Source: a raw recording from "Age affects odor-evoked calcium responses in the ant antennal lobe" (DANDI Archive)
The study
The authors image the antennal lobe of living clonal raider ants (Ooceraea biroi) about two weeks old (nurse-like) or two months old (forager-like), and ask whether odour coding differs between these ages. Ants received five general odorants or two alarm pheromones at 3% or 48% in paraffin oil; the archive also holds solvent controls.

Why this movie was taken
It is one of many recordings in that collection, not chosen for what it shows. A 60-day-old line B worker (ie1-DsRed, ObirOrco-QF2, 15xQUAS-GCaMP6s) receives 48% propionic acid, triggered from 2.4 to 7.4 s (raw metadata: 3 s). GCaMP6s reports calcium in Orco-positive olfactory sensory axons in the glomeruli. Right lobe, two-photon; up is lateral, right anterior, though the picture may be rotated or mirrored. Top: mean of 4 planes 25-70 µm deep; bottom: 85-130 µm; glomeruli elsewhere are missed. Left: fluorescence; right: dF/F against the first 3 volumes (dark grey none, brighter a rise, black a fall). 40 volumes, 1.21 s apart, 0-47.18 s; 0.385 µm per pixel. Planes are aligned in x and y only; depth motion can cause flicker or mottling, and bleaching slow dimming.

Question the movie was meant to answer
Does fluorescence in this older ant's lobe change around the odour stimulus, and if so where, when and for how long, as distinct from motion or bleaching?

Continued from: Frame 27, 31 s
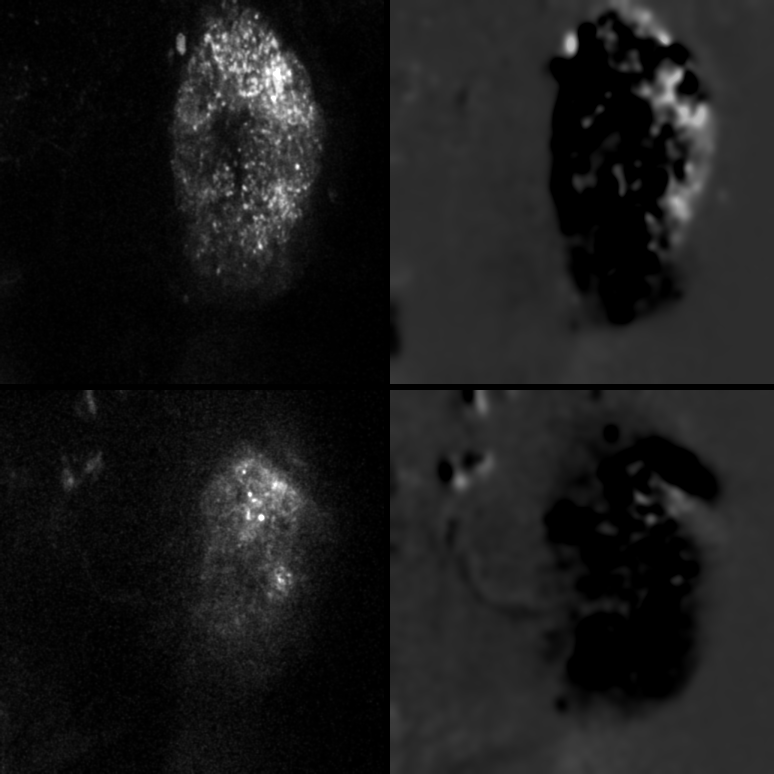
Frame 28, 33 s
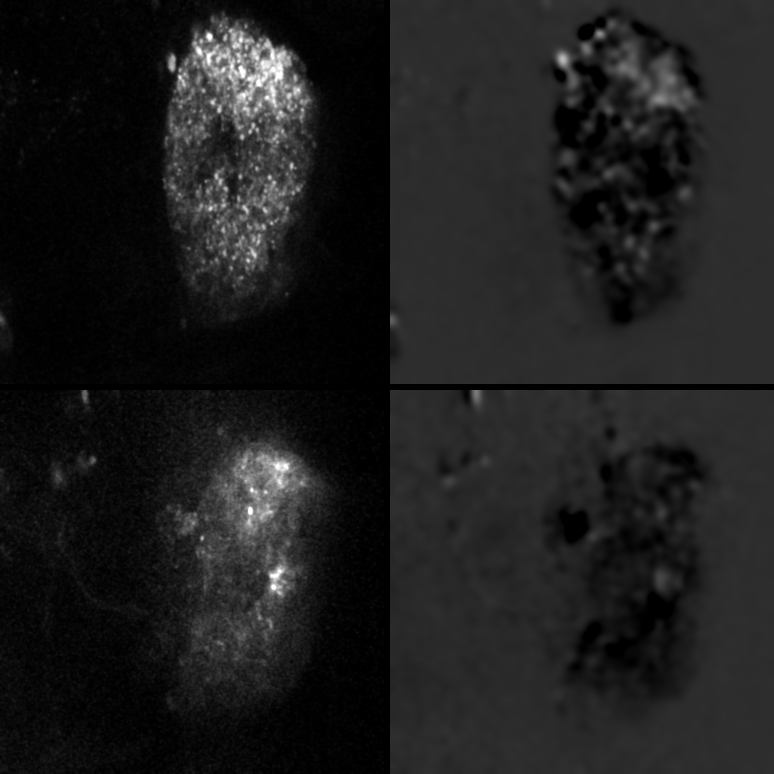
The lobe returns to near its resting position within one volume, showing that the near-global loss at 31 s was displacement rather than silenced sensory axons. The ring of superficial terminals disperses into the usual puncta, the anterior margin loses its rise, and the separate deep terminal group comes back into view.

The return is incomplete. That separate group remains about a third below baseline and the deep medial neuropil stays dim, both having lost signal in step with the jolts, so a residual change in depth or tilt is the likeliest cause. The superficial lateral-anterior rise, about 30%, is less clear-cut: it began before these jolts, and this ant's second acid trial develops a similar one without such a bout. A slow calcium change there and a slow tissue shift both remain possible.

The mid-lobe terminals are still bright, but their dF/F rise is now faint and smaller than at 29 s, with a strong dark patch on its medial side. Calcium could be clearing slowly, but the paired rise and fall fits a displaced cluster at least as well. No new glomerular response appears.

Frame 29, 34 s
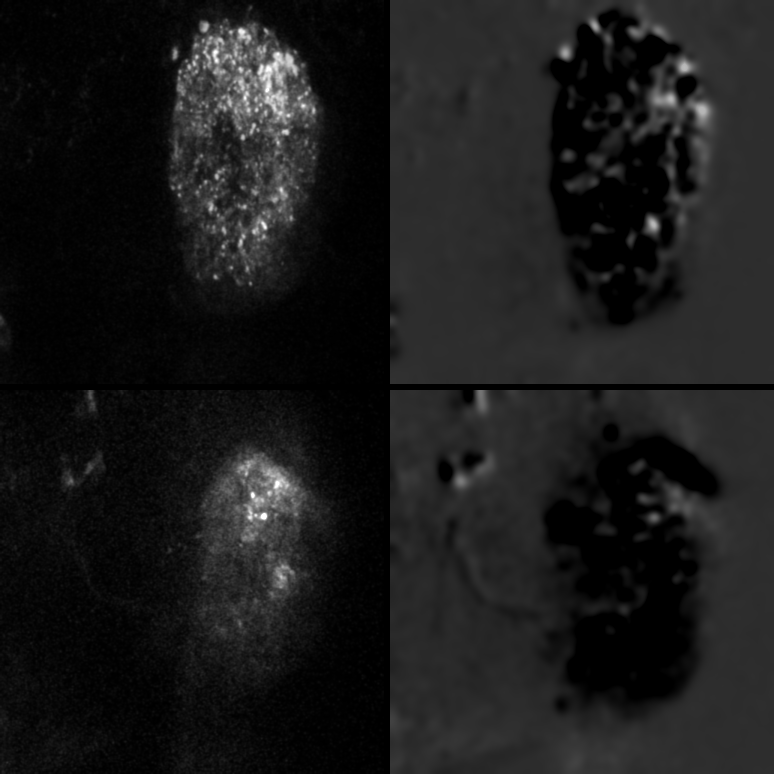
The lobe is jolted out of position again, about 2.4 s after the 31 s jolt, so the fall across most of both depths reports displaced tissue rather than silenced sensory axons. The superficial neuropil shifts anteriorly, losing signal along its posterior edge and rising thinly along the anterior one, while its medial end dims. In the deeper planes the lateral edge pulls inward, leaving a dark crescent, and the separate terminal group vanishes. The structures and thin fibre outside the lobe move too, with paired dark and bright edges, and altered odour input could not move them.

With jolts at 28, 31 and 34 s, the idea of bouts gains support; rhythmic gut, muscle or haemolymph movement is a guess.

The mid-lobe terminals remain visible but dimmer and more diffuse, and their dF/F rise is gone. That rise was already faint while the lobe was stiller at 33 s, so some calcium clearing is possible, but this volume cannot test it.

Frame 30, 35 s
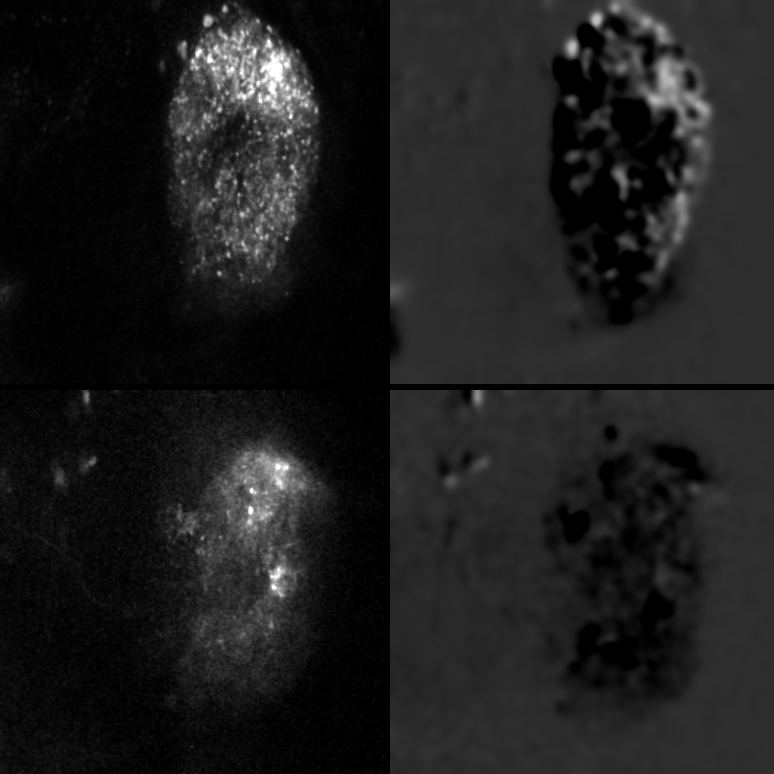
The deep part of the lobe springs back while the superficial part stays displaced, so the two depths no longer move in step. Among the deep terminals, the separate group reappears, the lateral edge extends again and the near-global fall shrinks to mild dimming with a few dark patches. In the superficial planes the dark core is wide and the puncta remain rearranged, with a rise along the anterior margin opposite a posterior loss. A tilt or stretch of the tissue could do this, but so could a jolt caught partway, because planes within one volume are scanned at different moments. Neither needs a change in sensory firing.

The mid-lobe terminals are bright again, yet only about at baseline in dF/F, with a dark patch on their medial side. Unlike at 29 s, their rise did not return with the lobe. That allows for slow calcium clearing, but a new resting position or bleaching could equally have removed it.

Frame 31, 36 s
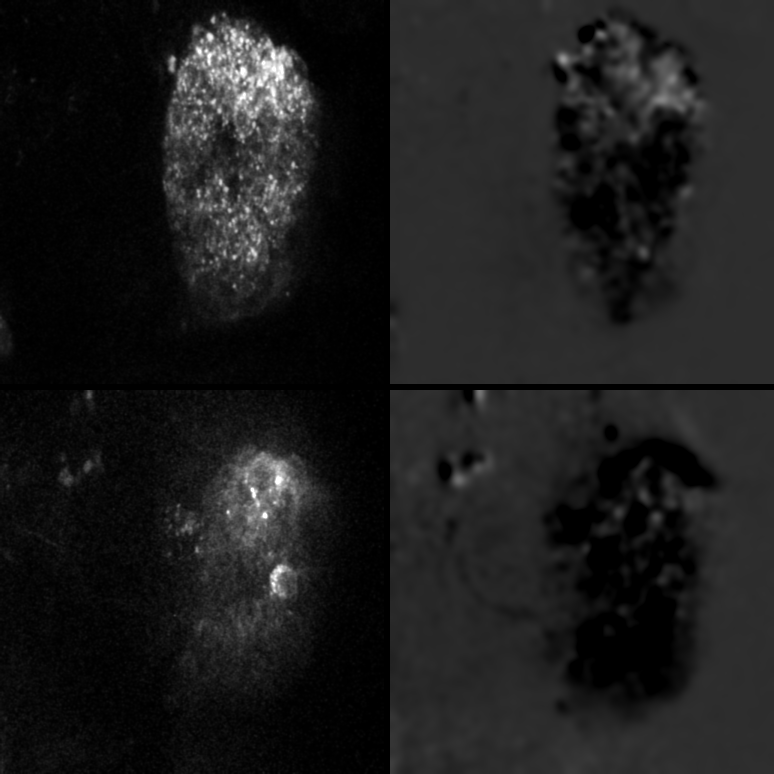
The two depths of the lobe have swapped states: the superficial part settles back while the deep part is now displaced. In the superficial planes the core narrows, the puncta regain most of their earlier pattern and the anterior rise collapses, leaving the familiar lateral rise above medial losses. Among the deep terminals, dF/F falls almost everywhere, a dark crescent opens at the lateral edge and the separate group thins. If the deep planes are scanned first, one short excursion spanning the two volumes could explain the swap; otherwise it needs two jolts. Either way, a lasting tilt, which I allowed at 35 s, now looks less likely.

The mid-lobe terminals now form a bright ring around a dimmer centre, supporting the single-glomerulus idea. In other insects sensory axons often fill a glomerulus's outer shell, so the shifted planes probably cut through it at another level. With no clear dF/F rise there, the ring shows anatomy, not renewed calcium entry.

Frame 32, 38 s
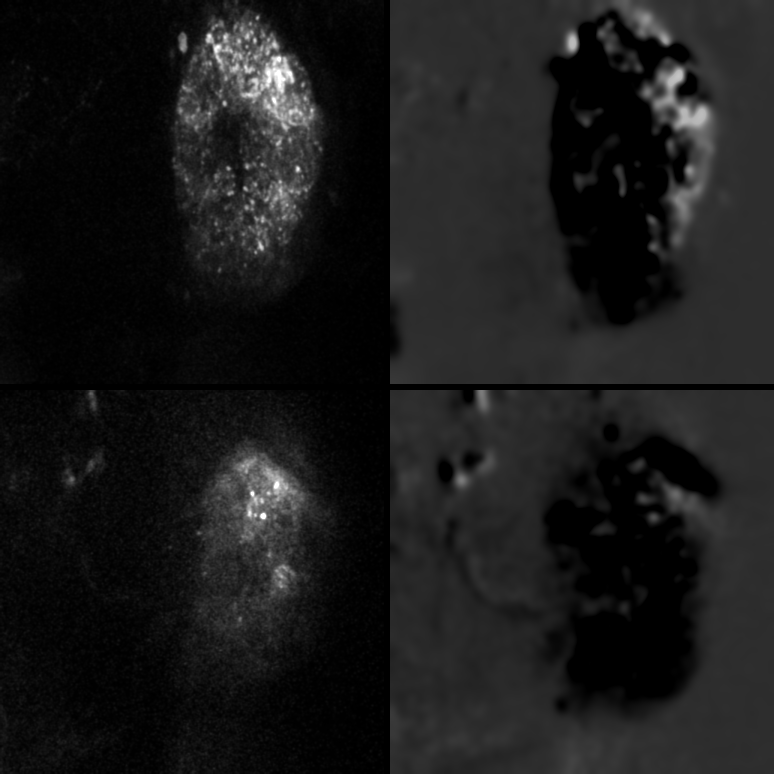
The lobe is displaced at both depths again, so the near-global loss reports moved tissue rather than silenced sensory axons. The superficial neuropil shifts anteriorly, pulling away from the small body beside it, with a strong posterior fall opposite a rise along the anterior margin. Firing could raise terminals there, but could not move the lobe's border. Among the deep terminals the separate group vanishes while the lateral crescent stays dark.

This revises my 36 s timing. If the superficial planes are scanned first, the 34 s jolt lasted into early 35 s, the lobe rested, and a second jolt began during 36 s and continues now. That needs fewer excursions than deep-first scanning, and still no lasting tilt.

The mid-lobe ring shrinks and dims without a dF/F rise, as expected if the planes cut nearer the glomerulus's edge. Some 30 s after the nominal valve closing, this says nothing about calcium clearing.

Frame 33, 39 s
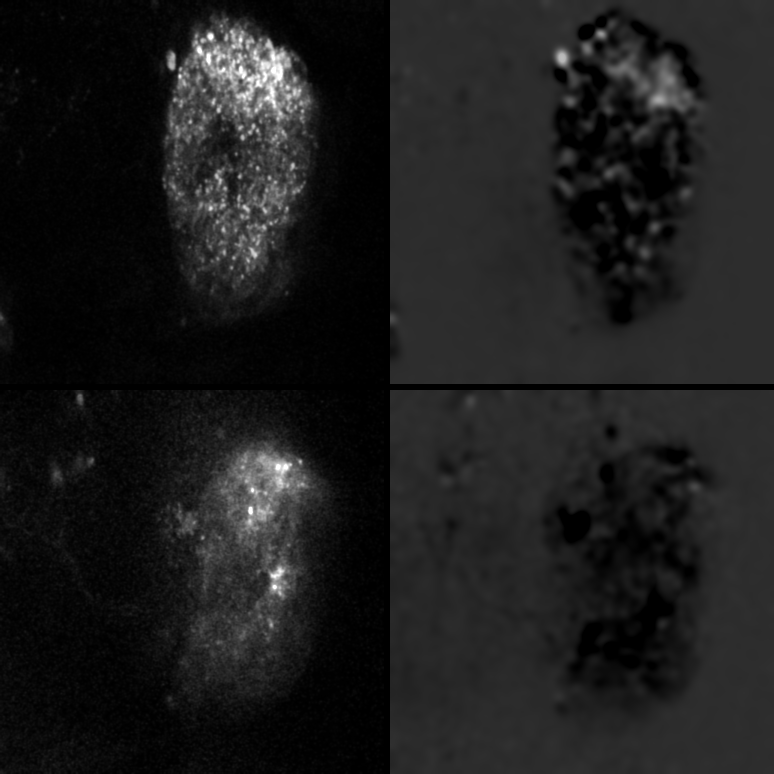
The lobe springs back at both depths within one volume, confirming that the near-global loss at 38 s was displacement rather than silenced sensory axons. In the superficial planes the posterior fall and anterior-margin rise break up into fine mottling, as expected when individual puncta sit slightly off their baseline positions. Among the deep terminals, the lateral edge extends again and the separate group reappears. Because both depths recover together, this volume does not test the scan-order idea.

The return is again incomplete: the separate group stays more than a third below baseline and the deep medial neuropil about 30% below. This ant's oil trial loses only about 5% from the deep lobe over a whole recording, so bleaching is a minor part and a lasting shift in depth or tilt the main one. The smooth lateral-anterior superficial rise persists.

The mid-lobe ring closes into a compact bright cluster, yet, as at 35 s, without a dF/F rise. The odour-linked signal there has therefore ended or been masked; slow calcium clearing is likely part of this, but the surrounding deep neuropil has dimmed too, so drift prevents timing its end.

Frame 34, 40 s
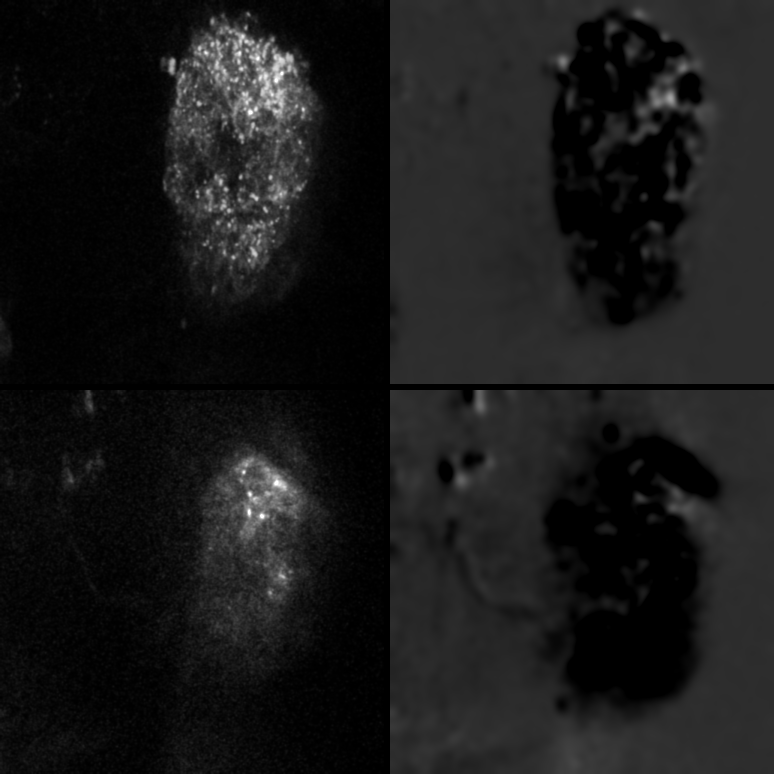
The lobe is being jolted again, so the near-total fall among the deep terminals reports displaced tissue rather than silenced sensory axons. The deep lateral edge pulls inward and leaves a dark crescent, the separate terminal group vanishes and the medial half dims. Structures outside the lobe shift anteriorly with paired dark and bright edges, which altered odour input could not cause. The superficial core and outline stay near rest, yet the superficial terminals lose about a quarter of their signal, the lateral-anterior rise fragments, and a thin straight gap cuts across the neuropil toward its medial end, as if the tissue jumped while those planes were being scanned.

This mismatch repeats 36 s and again fits superficial-first scanning of a jolt that began partway through the volume. If so, the superficial planes should be clearly displaced in the next volume, unless the jolt is very brief.

The mid-lobe cluster loosens into dimmer puncta without a clear dF/F rise, while bright terminals outline a darker centre at the lateral end, perhaps another glomerulus's shell. Both changes probably reflect sectioning at a different level, not calcium.

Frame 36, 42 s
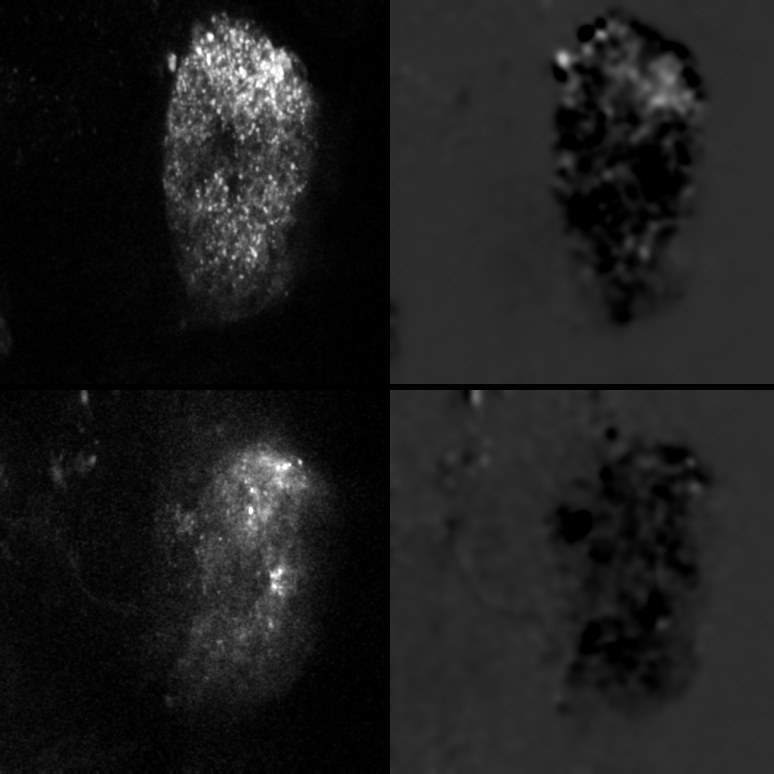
The lobe completes one jolt and returns to rest at both depths by 42 s, so its swings in signal again report moving tissue rather than firing. The order matches the prediction at 40 s: at 41 s the superficial terminals are strongly displaced, with a posterior fall opposite an anterior rise, while the deep terminals are already partly recovered. This supports superficial-first scanning of a single excursion lasting roughly one volume. It weakens the idea that the depths move independently, though some deformation is possible.

After the return, the separate deep terminal group is visible but still well below baseline, and the deep neuropil remains dim, about a fifth down. The superficial lateral-anterior rise becomes smooth again beside medial losses. Its level, about 30%, is close to that before the bout's later jolts, so these did not create it; a late calcium change or slow tissue shift remains open. The mid-lobe terminals are compact and bright but show no dF/F rise, so even at rest nothing there now indicates raised calcium.

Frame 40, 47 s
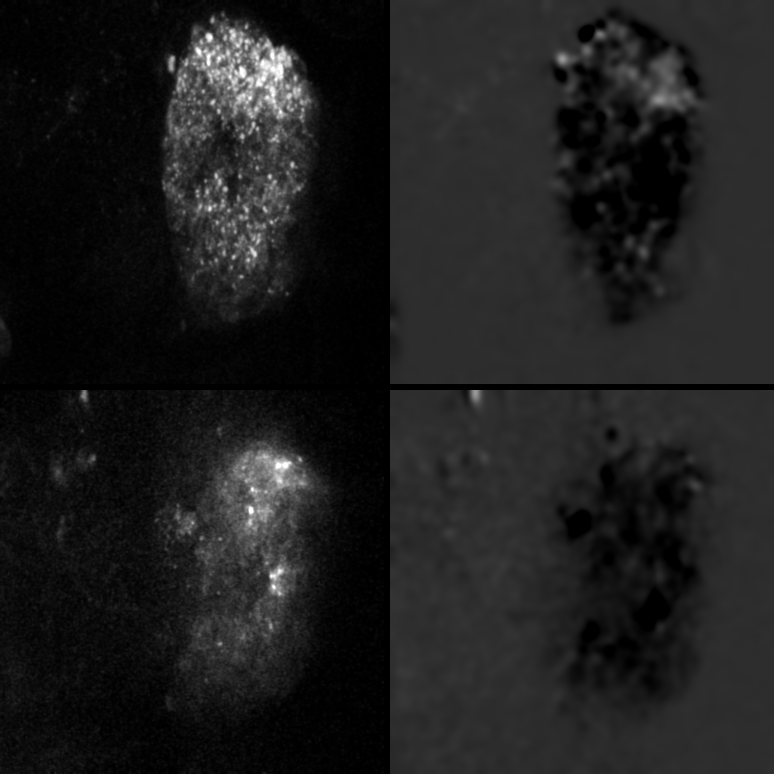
The lobe stays still from 42 to 47 s, so the latest bout of jolts has paused, and the sensory terminals show no new calcium rise. The superficial lateral-anterior rise holds at about 30%, beside medial losses. This ant's second acid trial reaches a similar late plateau with far less jolting, and its oil trial stays flat, so it is stimulus-linked or at least repeatable; whether calcium or a slow tissue shift is unresolved. The separate deep group remains visible while its dF/F loss tightens to a spot on the side facing the lobe, which suits partial displacement better than silenced axons. The thin fibre beside the deep lobe fades, so slow depth drift probably continues. The mid-lobe terminals stay bright without a dF/F rise, beside a persistent dark patch.

Overall, the recording shows a small, local response that is probably to propionic acid: the mid-lobe group steps up by about 20% at 8 s and plateaus to 13 s, with a briefer lateral partner, and both recur with acid but not with oil. Only the later, movement-linked part is ambiguous. In flies, neurons tuned to this acid use Ir8a rather than Orco (PMC8635857), so dedicated acid channels may be unlabelled here.

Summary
Orco-positive sensory neurons send axons from the antenna into antennal lobe glomeruli, where GCaMP6s reports the calcium that enters their terminals as they fire. The lobe's output and inhibitory neurons are unlabelled. At 0 s resting terminals fill the superficial planes, with sparser bright clusters at depth. The superficial lobe shifted briefly at about 1 s, before the odour, and the whole lobe jolted at 4 and 7 s, returning within about a volume. At 8 s two deep terminal groups were brighter. The lateral one, about 10% up, faded by about 11 s. The mid-lobe one held about 20% to 13 s, broke up during a slip at 18 s, partly returned, and was near baseline by 27 s. Dim tissue posterior to the lobe rose by 20-30% at about 10-13 s and was back by 21 s. A second bout of jolts from about 27 to 41 s repeatedly rearranged puncta and hid the separate deep group. The superficial lateral-anterior terminals dipped about 15% by 11-15 s, then climbed from about 23 s to a plateau near 30%, held through the still period from 42 to 47 s. Deep losses arrived in steps with the jolts, so they are mainly a depth or tilt offset.

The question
Yes, probably, in a small part of the lobe. The largest changes are motion: the swings at 4 and 7 s reverse quickly, redraw the lobe's border and resemble the jolts from 27 to 41 s. But the mid-lobe deep group stepped up between 6 and 8 s, during or just after the pulse, and stayed up while the lobe was still. The same group and its lateral partner rose from about 7 s in this ant's second 48% propionic acid trial, by about 30% and 19%, and showed no such step in its oil trial. That makes odour-evoked calcium in one or a few glomeruli the best reading, with an onset about 4-5 s after the trigger. How long it lasts is uncertain, because slips, drift and jolts distort it after about 16 s. Widespread activation in the sampled planes did not occur. The superficial lateral-anterior dip and late rise also recur with acid and not with oil, but could be slow tissue movement. Two acid trials and one oil trial in one ant are few, and the oil trial's planes differ somewhat.

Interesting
1. The jolts may partly be a reaction to the acid. Both acid trials from this ant jolt at 4 s, about 1 s after the trigger, and the oil trial never does; yet this recording also moves at 1 s and from 27 s. I am confident of the movement, moderately of the link. Filming the antennae, mouthparts and abdomen during randomised acid, oil and no-puff trials would test it.

2. The mid-lobe terminals form a ring around a dimmer centre at 36 s, when displaced, and the same cluster is a ring at rest in the second acid trial. This suggests one glomerulus whose sensory axons occupy mainly its shell. I am moderately confident. A fine z-stack with synaptic and projection-neuron labels would show it.

3. Few labelled terminals respond to a strong acid stimulus. In flies, acid-tuned neurons, including those for propionic acid, depend on Ir8a (PMC8635857), so the ant's main acid channel may lack Orco and be invisible here. This is a guess; imaging an Ir8a-labelled line, or a pan-neuronal one, with a calcium-independent reference would test it and would also settle the slow superficial change and the glow behind the lobe.

